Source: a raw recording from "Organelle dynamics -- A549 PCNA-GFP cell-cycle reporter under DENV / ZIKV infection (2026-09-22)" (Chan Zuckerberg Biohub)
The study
The archive films live A549 human lung adenocarcinoma cells, endogenously tagged with PCNA-GFP, a reporter of S-phase replication foci. Cells are uninfected or infected with dengue or Zika virus at MOI 5 (70,000 seeded per well) and imaged in 3D on a light-sheet and label-free microscope.

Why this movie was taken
It is one of 28 fields of the dengue well, collected alongside 28 uninfected (C2) and 28 Zika (C4) fields so that cell cycle and cell state can be compared; it was not chosen for what it shows and may be uneventful. Left: PCNA fluorescence (white). Right: label-free phase of the same field, one plane. 91 frames, 30 min apart, from 3 to 48 h after infection; virus was added before filming. 0.227 µm per pixel. No channel reports which cells are infected. Fluorescence is a projection that may not span the cells' whole depth, shown at gamma 0.55 with fixed contrast; the brightest parts can saturate. Bleaching, drift and focus are uncorrected. Fields of one well can overlap and are not independent replicates.

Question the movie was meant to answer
How do the level, pattern and location of PCNA, and the shape, division and survival of the cells, behave over time after exposure to dengue virus, and do they differ from uninfected cells?

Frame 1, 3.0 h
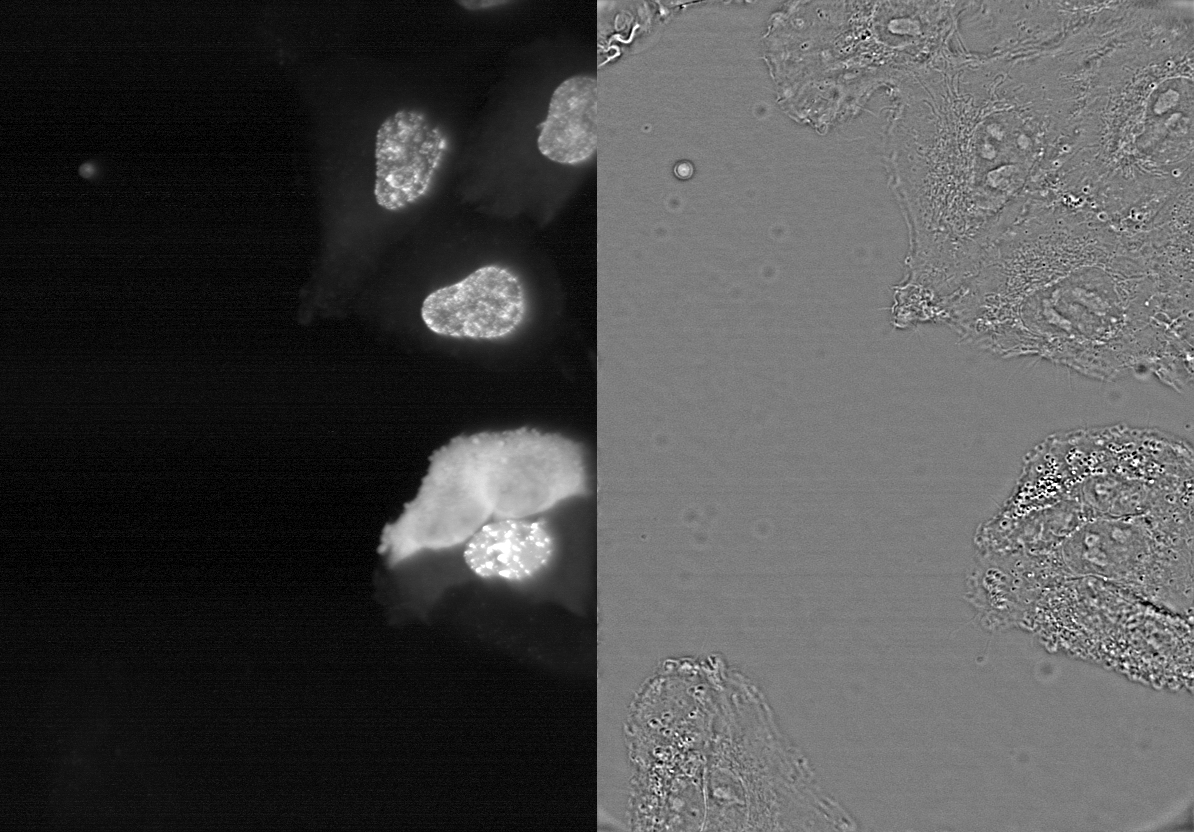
These A549 lung carcinoma cells form small adherent islands around open substrate, and their tagged PCNA reports DNA replication. PCNA is the sliding clamp that holds polymerases on DNA. Typically it is diffuse in the G1 and G2 nucleus, and gathers into many fine foci in early S and fewer, larger ones in late S as heterochromatin is copied. Dengue virus replicates its RNA in the cytoplasm on ER membranes, so any effect on PCNA would be indirect, through cell-cycle control, stress or death. At 3 h, virus is probably still entering and beginning translation, and nothing here shows which cells are infected.

The cells are unsynchronised and several are replicating DNA. In the upper island, the nucleus nearest the free edge carries the coarsest, highest-contrast foci, suggesting mid to late S; the nucleus below it has dense finer foci, and the right neighbour finer and fainter ones still, consistent with early to mid S. In the lower island, one nucleus has large bright foci, suggesting late S. Beside it, what look like two abutting cells hold PCNA-GFP signal throughout the cell body, yet they are spread and phase shows nucleoli, arguing against mitosis; altered tag expression or localisation is possible. The lowest cells have almost no signal, perhaps because they lack the tag. The cells are mostly spread and intact, giving a baseline for later change.

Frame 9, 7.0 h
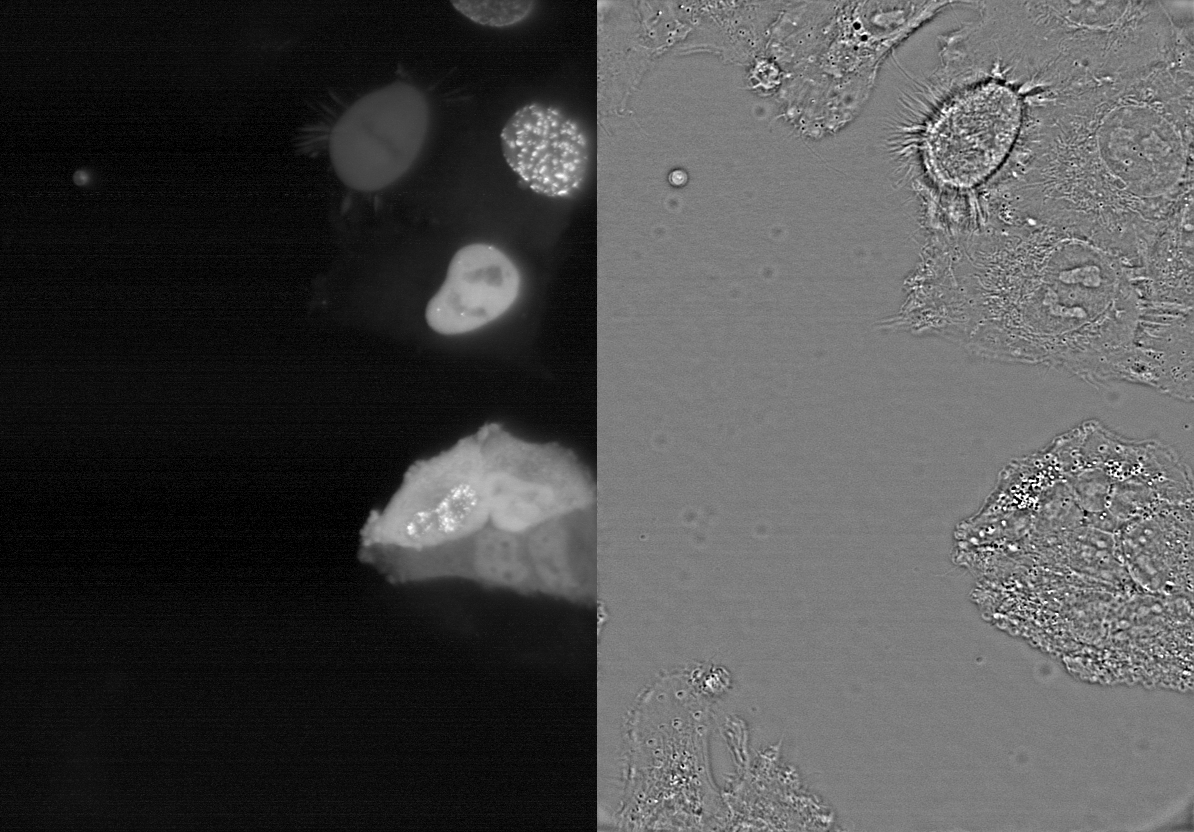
The cells are completing S phase and dividing on schedule, so these cells show no cell-cycle block by 7 h, though their infection status is unknown. In the lower island, the late-S nucleus loses its foci by 3.5 h, as expected when replication ends and clamps unload. It rounds up by 5.5 h, and by 6.5 h two daughter nuclei lie in respread cytoplasm, with PCNA through the cell bodies after envelope breakdown.

The upper-left cell loses its foci by 4.5 h and at 7 h is rounded on retraction fibres, its dark midline band probably a metaphase plate excluding PCNA. The cell below coarsens its foci, then is nearly diffuse by 6.5 h, probably entering G2; the right neighbour's foci sharpen as replication proceeds. A low-signal cell of the lower-left group also rounds on retraction fibres at 6.0-6.5 h and is spread again by 7.0 h, probably dividing.

One whole-cell-bright cell now forms nuclear foci, so its tagged PCNA can still load, probably in S phase. The pair may be daughters of an earlier division.

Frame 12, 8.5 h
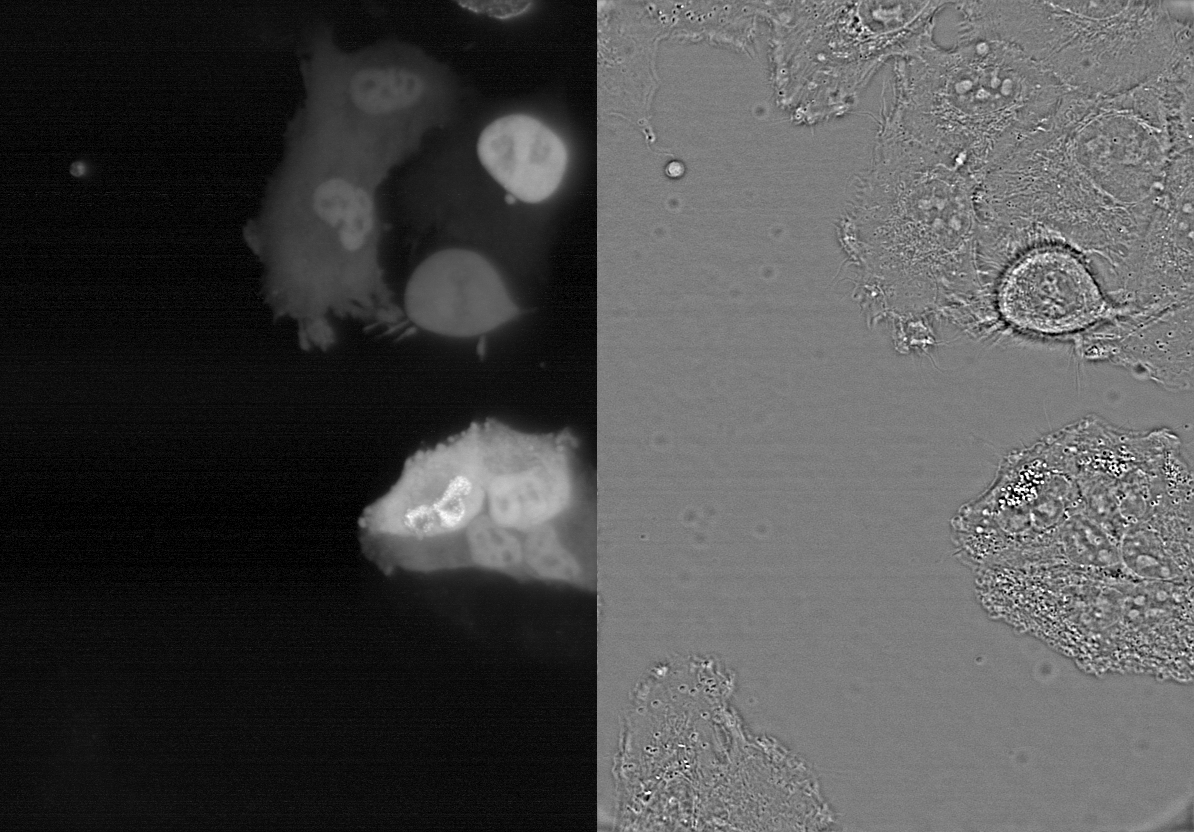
Three cells in the upper island pass successive cell-cycle transitions, so replication and division still run on after 8.5 h of possible infection. The metaphase cell has split by 7.5 h, its daughters blebbing as cortical contractility resolves. By 8.0 h they are respreading with re-formed nuclei; PCNA is modestly nuclear but still fills the cytoplasm, so re-import is incomplete.

The cell below them loses its last few foci by 7.5 h, keeps an intact nucleus at 8.0 h, and is rounded on retraction fibres at 8.5 h. Its PCNA has spread through the cell, showing envelope breakdown; a faint midline band suggests chromosomes aligning. Its G2 was brief, about 1-1.5 h. The right neighbour drops from dense to sparse foci by 7.5 h and none by 8.0 h, so it finished S phase. A small PCNA-positive body beside its nucleus may be a micronucleus.

In the whole-cell-bright cell, foci become denser as replication continues. Its cytoplasmic PCNA has persisted since 3 h, making recent division a weaker explanation than altered tag expression or localisation.

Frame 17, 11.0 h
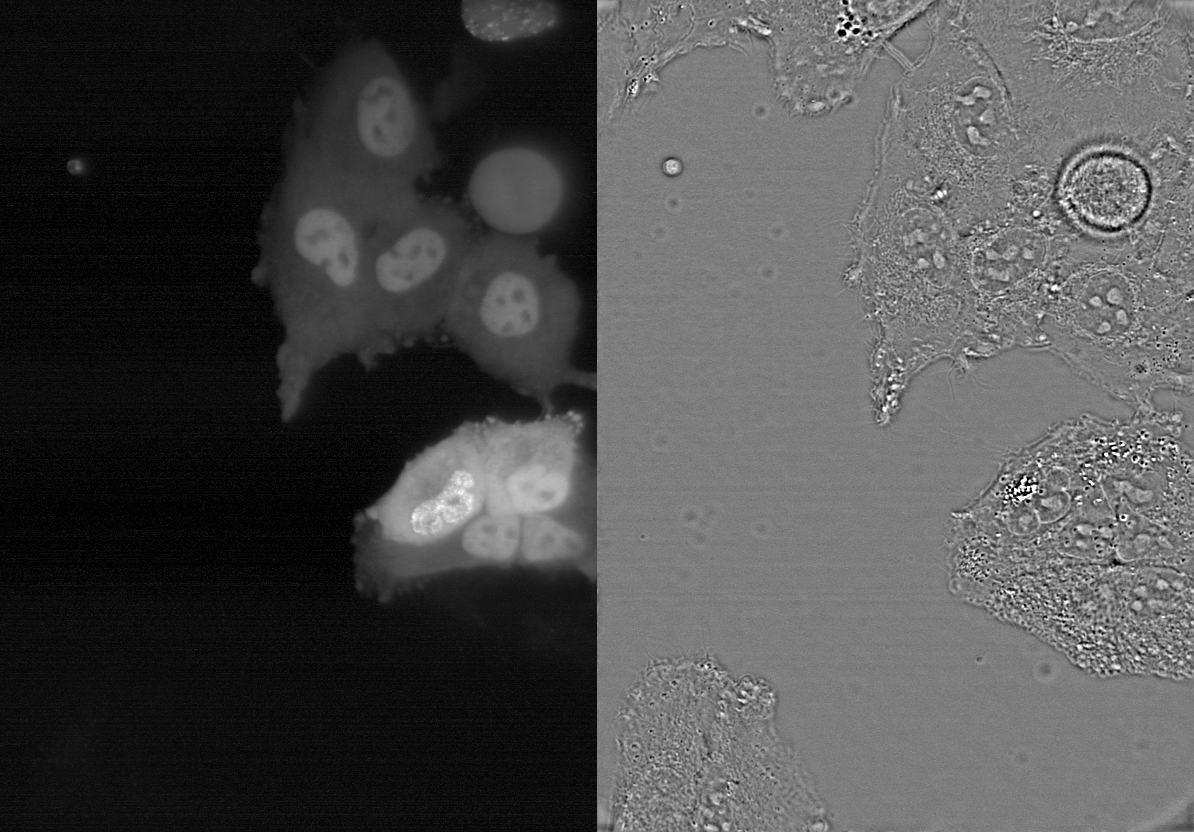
The remaining G2 cell of the upper island enters mitosis while its neighbour finishes dividing, so all three cells followed there since 3 h have now reached mitosis. The cell rounded at 8.5 h is elongating and furrowing by 9.0 h, its poles blebbing. By 9.5 h its daughters have re-formed nuclei, and by 11.0 h they have respread, with PCNA increasingly nuclear as import through the rebuilt envelope proceeds. The older daughters show the same recovery and no foci, consistent with G1.

The right neighbour keeps a diffuse, bright nucleus through 10.0 h. At 10.5 h its nucleolar shadows are changing, perhaps prophase. At 11.0 h it is round, with dimmer, even PCNA: envelope breakdown has diluted the nuclear pool through the cell. Its G2 lasted about 2.5-3 h, longer than its neighbour's.

The whole-cell-bright cell still carries dense foci, and a nucleus at the island's upper edge shows discrete foci, so replication continues too.

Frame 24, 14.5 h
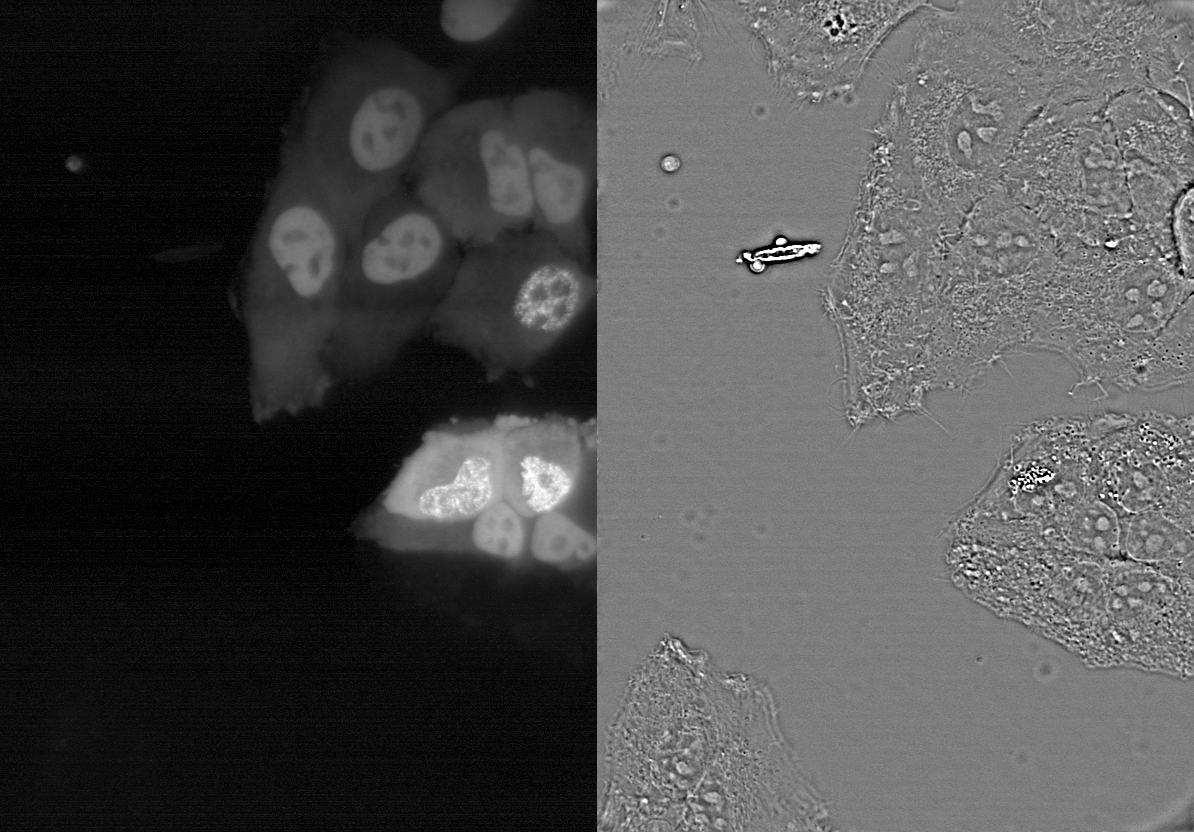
The cells are now entering new S phases as well as finishing old ones, so some are passing the G1/S commitment point at least 12 h after virus was added. In the lower island, the second whole-cell-bright cell is diffuse at 11.5 h but full of bright foci by 12.0 h. PCNA loads abruptly as origins fire, and its persistent cytoplasmic pool does not prevent this. Its neighbour has replicated since about 7 h, so if they are sisters, their G1 lengths differed by roughly 5 h.

In the upper island, a cell with faint foci at 13.0 h has many by 13.5 h. It is the right-hand daughter of the 9.0 h division, so its G1 lasted only about 4 h; its sister and both daughters of the 7.5 h division remain diffuse. The cell rounded at 11.0 h cleaves by 11.5 h and its daughters re-form nuclei by 12.0 h. The upper-edge nucleus gathers its PCNA into a few large clumps at 13.0 h and loses them by 13.5 h, a late-S pattern followed by the end of S phase. A low-signal cell rounds at 11.5 h and respreads by 12.0 h, probably dividing.

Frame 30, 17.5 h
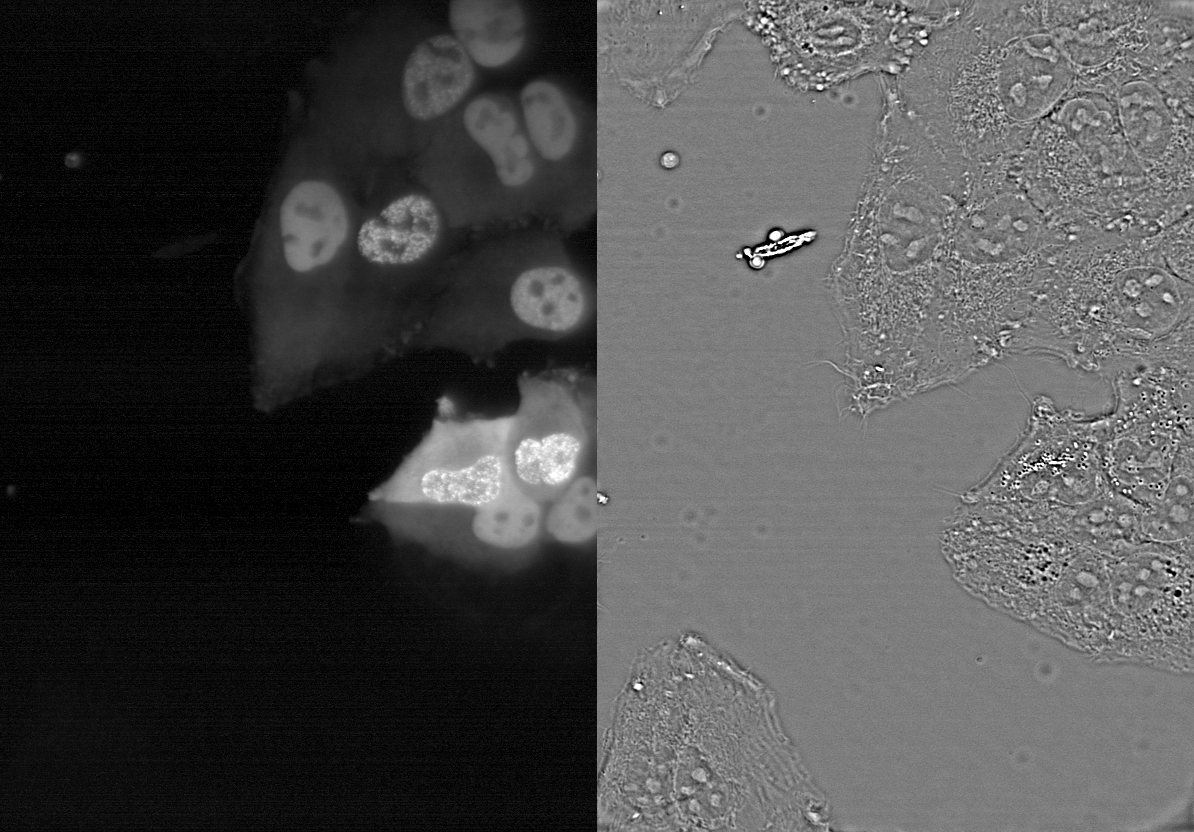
Two more G1 cells in the upper island commit to replication, so G1/S entry still works at 16-16.5 h after dengue virus was added. The central nucleus is nearly even at 15.5 h and speckled by 16.0 h; the upper one follows by 16.5 h, as PCNA loads at newly fired origins. The central cell is the sister of the one that entered S at 13 h, so its G1 of about 7 h was 3 h longer; the upper cell is a daughter of the 7.5 h division, with a G1 of about 9 h. Its sister, the left nucleus, remains diffuse.

The cell that entered S at 13 h keeps sharp foci to about 16.5 h, then they become finer and lower in contrast by 17.0-17.5 h. At only about 4 h into S, a changing replication pattern is likelier than completion. The first whole-cell-bright cell has now replicated for about 10 h without visible arrest or death; in an uninfected field of this experiment one S phase lasted about 18 h, so this is not slow. A low-signal cell at the upper edge rounds at 15.0 h and respreads with blebs from 15.5 h, probably dividing.

One daughter nucleus from the 11.5 h division becomes deeply constricted by 17.0 h, probably by mechanical or cytoskeletal deformation; it shows no foci, and its cell looks intact.

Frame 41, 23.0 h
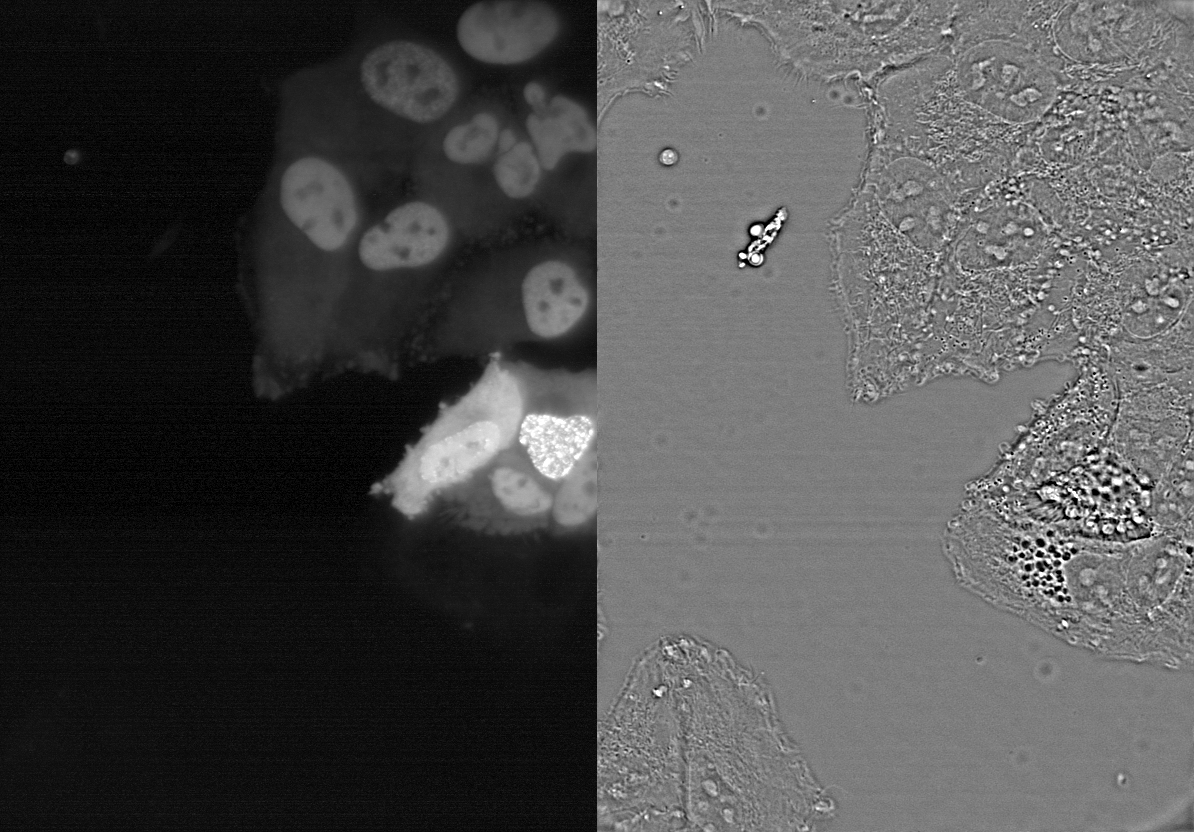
Replication now falters in cells that had just begun it, while others show nuclear or cytoplasmic abnormalities. In the upper island, the central nucleus's foci are sharp at 16.0-17.5 h and near baseline by 19 h; its right-hand sister's have faded to faint texture, and the upper nucleus keeps only fine, faint speckles after 17.5 h. None passes through the large late-S clumps or reaches mitosis by 23 h. In an uninfected field of this experiment, a nucleus followed through S kept distinct foci for about 18 h and ended in coarse clumps. Replication probably slowed or stalled here, although foci too fine to resolve are possible. The left nucleus has not entered S. The first whole-cell-bright cell keeps dense foci through 21 h and only a few peripheral ones at 23 h, ending an S phase of about 15 h, close to the uninfected length. The other still replicates.

The constricted nucleus narrows further and looks like two separate lobes by 23 h. Its adjacent sister also becomes lobed, so an inherited mitotic or lamina defect is now plausible. Neither shows apoptotic condensation.

Vacuole-like bodies enlarge in a low-signal cell. Beside it, a daughter of the 5.5-6.5 h division, diffuse in PCNA, abruptly retracts at 23 h with its nucleus still present; early death, stress or pre-mitotic rounding are possible. Neither change identifies dengue infection.

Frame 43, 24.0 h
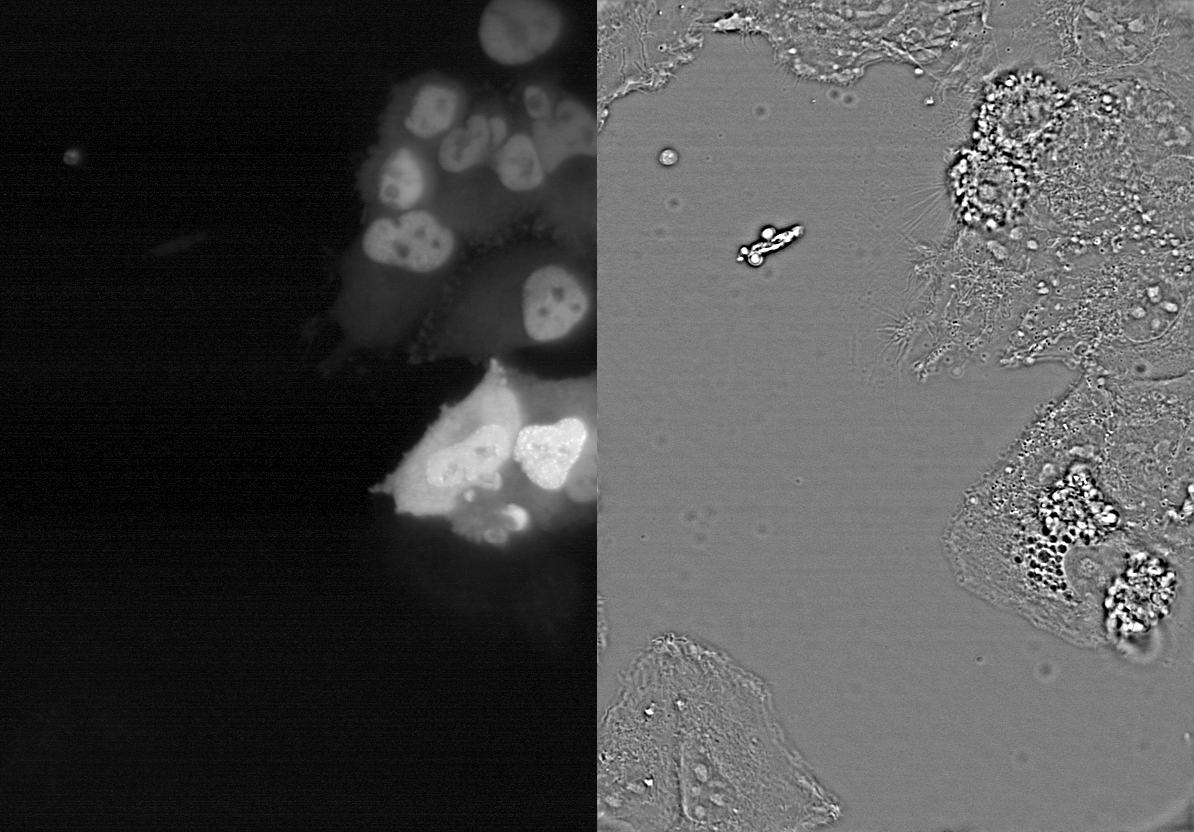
Cells are now dying, the first clear deaths followed here. The lower-island cell that had retracted by 23 h breaks its PCNA-positive nucleus into several small bodies by 23.5 h and shrinks to a blebbed cluster with a bright condensed remnant by 24 h. This settles the earlier ambiguity in favour of death, with an apoptosis-like form: caspases probably dismantle the lamina and drive cortical contraction. Its PCNA was diffuse beforehand, so death did not require ongoing replication. A low-signal neighbour also collapses into a blebbing mass, while the vacuolated cell beside it stays spread.

In the upper island, the left-edge and upper cells abruptly contract between 23.5 and 24 h, leaving retraction fibres. They are the two daughters of the 7.5 h division, and they contract together although one was still finely speckled and the other had never entered S phase, so shared inheritance or contact may matter more than cell-cycle stage. Their nuclei shrink but retain PCNA and nucleolar shadows, arguing against mitosis; early apoptosis is likely, though unproven.

The second whole-cell-bright cell's foci become few and small at an unchanged PCNA level, a change in replication pattern or a pause. The clustering of deaths around 24 h fits infection or shared stress, but neither can be assigned.

